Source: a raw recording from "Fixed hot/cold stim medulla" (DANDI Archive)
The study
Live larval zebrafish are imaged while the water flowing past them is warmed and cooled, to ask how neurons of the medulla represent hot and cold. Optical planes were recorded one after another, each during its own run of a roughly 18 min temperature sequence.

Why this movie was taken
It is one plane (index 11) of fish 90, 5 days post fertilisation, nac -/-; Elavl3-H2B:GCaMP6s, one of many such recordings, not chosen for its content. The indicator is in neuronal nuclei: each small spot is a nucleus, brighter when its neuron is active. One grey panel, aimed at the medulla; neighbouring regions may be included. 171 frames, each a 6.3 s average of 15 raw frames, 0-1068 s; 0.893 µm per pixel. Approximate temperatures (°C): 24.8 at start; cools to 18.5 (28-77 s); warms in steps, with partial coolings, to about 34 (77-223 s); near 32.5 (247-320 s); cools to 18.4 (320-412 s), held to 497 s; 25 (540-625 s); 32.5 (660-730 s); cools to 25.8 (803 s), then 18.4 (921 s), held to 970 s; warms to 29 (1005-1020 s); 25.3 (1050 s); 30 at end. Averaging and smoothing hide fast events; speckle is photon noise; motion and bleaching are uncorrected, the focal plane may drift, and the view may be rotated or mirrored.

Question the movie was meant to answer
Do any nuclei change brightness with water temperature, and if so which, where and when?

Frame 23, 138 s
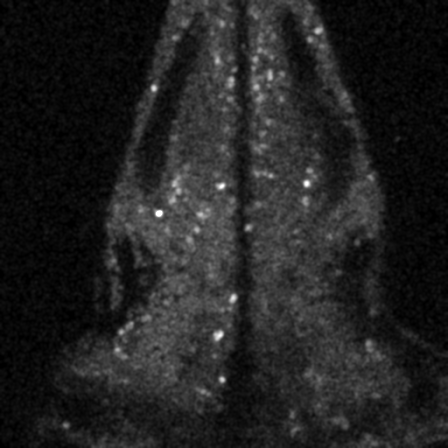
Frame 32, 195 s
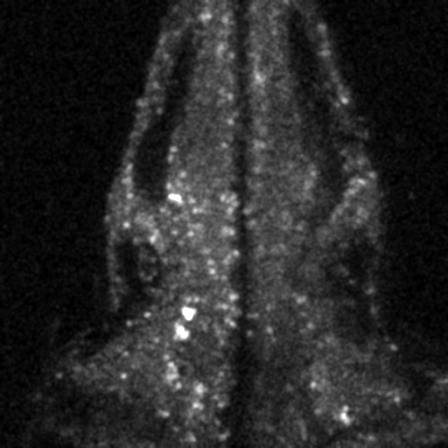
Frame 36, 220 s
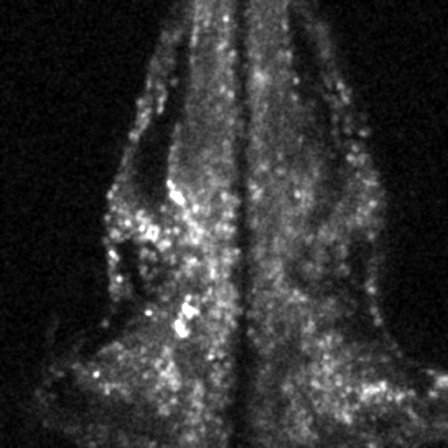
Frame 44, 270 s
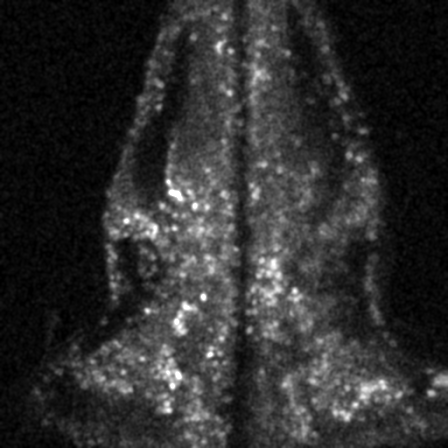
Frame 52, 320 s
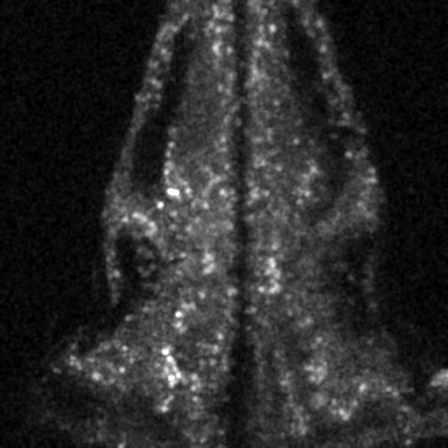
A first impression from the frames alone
The edge pair fires again each time the water reaches its cold minimum, as if signalling arrival at an extreme. The site lights near 82-100 s, 421-433 s and 916-967 s. The water reaches its minimum near 77, 412 and 921 s, so each reactivation falls around the end of cooling rather than at a fixed phase of rewarming: rewarming begins at once in the first cycle, but only after a long hold in the other two. The same position carries one of the strongest warm responses. A neuron responding to both extremes, or to cooling stopping (rebound when cold-driven inhibition ends), would be unusual beside simple hot and cold channels. The notes say it may answer both extremes, but do not make this timing comparison.

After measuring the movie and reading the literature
Heat-active nuclei re-brighten in cold; focus drift contributes
Two neighbouring hindbrain nuclei that glow strongly in warm water also brighten more weakly around all three cold spells of one recording, but whether this marks reaching the coldest point cannot be shown, and part of it follows slow drift of the microscope's focus.

What is missing comes first: no volumetric recording, raw frames or ramps to different minima are available, so the cause cannot be settled, and all three minima lie at 18.2-18.5 C, so 'arrival at an extreme' cannot be separated from a simple cold threshold.

The first reader saw a pair of nuclei at the edge of the left neuropil, bright in heat, light again near the three coldest points. The pair is real: in the image plane the same two spots, about 5 px apart, are found in early heat and in three of three cold spells. A third neighbour is active only in heat. This is one pair in one recording.

The timing is mixed. The right nucleus reaches half its rise 2-8 s after each minimum, as the reader's idea predicts. The left is 21 s early in the first cycle, 15 s late in the second and 4 s early in the third. In the second cycle neither had gone dark after the heat, and both are off by 452 s while the water is still coldest; in the third both stay raised for the whole hold. The pair is also visible at 0-12 s in steady 24.8 C water.

That last fact suggested focus. A depth index measured away from the site is high at the start, in heat, at 88 s and at 421 s, and slightly raised near 936 s. A nucleus just below the plane would thus look tuned to both extremes. In cool frames the right nucleus follows this index closely (rho about 0.8), the left less (0.41-0.47), and a neighbouring persistent nucleus fades when the index is high. The index is indirect: brain-outline width and a lumen brightness ratio agreed with it, neuropil-edge position and lumen area did not.

Drift is not enough. At matched depth, cold frames exceed warmer ones for both nuclei in cycle 1 and for the left in cycle 3; the right is only slightly above in cycle 3, and cycle 2 has too few matched frames. The cold hold at 452-496 s shows a deficit, so a real cold response would have to adapt.

It does not repeat: plane 10 lacks the second peak (0 of 1), and depth-matched hot-plus-cold nuclei are 2 of 178 hot ROIs against 2.9 expected. Across five movies only fish 71 is above expectation, 4 against 1.3.

No source paper was found. Neurons driven by hot and cold are known in rat spinal cord and fly, and axial-motion artefacts are known. A modest dual response is plausible; stacked nuclei and drift remain open; the arrival signal is not established.

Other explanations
1. Focus drift alone, on a nucleus slightly deeper than plane 11. For: b's tracking, lit at 0 s, shared high index in heat and at cold ends, fading neighbour. Against: depth-matched excess. About 15%.
2. Signal of arrival at the minimum, or rebound when cooling stops. For: b half-rises +2 to +8 s from the minimum in 3 of 3 cycles; both peak 11-21 s after the first two minima. Against: a half-rises 21 s early in cycle 1; cycle 3 plateau to rewarming; no off-state before cycle 2; the depth index peaks at the first two of the same moments. All minima are 18.2-18.5 C, so arrival and a plain cold threshold cannot be separated here. About 8%.
3. Different heat- and cold-driven nuclei stacked at the same x,y. For: depth does change between states. Against: the two-spot geometry is kept within about 1 px. About 12%, not excludable in a single plane.

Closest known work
Nearest: PMC8687733 (opened, passages read): most rat deep dorsal-horn WDR neurons respond to noxious hot and cold. Same: hot and cold convergence in a vertebrate. Differs: spinal cord, noxious range, no end-of-cooling timing.
PMC10624821 (opened, passages read): Drosophila TPN-III and TLHON neurons give ON bursts to heating and cooling. Same: one neuron, both directions. Differs: onset of change, not end of cooling; fly.
PMC7318612 (opened, passages read): axial shifts cause false intensity changes in single-plane two-photon imaging. Same: artefact mechanism. Differs: mouse synapses, locomotion.
PMC12151342 (keyword search only): zebrafish temperature and motor integration; only reference-list text returned.
Left as new: only a possible case in innocuous-range larval zebrafish medulla, n = 1 pair.

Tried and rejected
Missing tests: volumetric depth correction, raw unaveraged frames, and ramps with other minima cannot be run on these files. Run in answer to the check: depth-matching repeated with three index versions; population count; half-rise times. Population: depth-matched excess in all three cold windows occurs in 7 of 424 ROIs, 2 of 178 hot ROIs (one is this pair, merged as one ROI), expected 2.9, so the hot-plus-cold combination is not enriched. Third nucleus c as the cold source: rejected. x,y offset: rejected. Pure drift: not sufficient. Projection and processing: 6.3 s averaging cannot create episodes several frames long but limits onset precision; 1.3 px smoothing partly blends a and b; clipping (up to 610 pixels per frame in the field) prevents heat/cold amplitude comparison; single-plane sampling with drift could create or reshape the cold peaks. The depth-index script first gave no output and was rerun lighter.

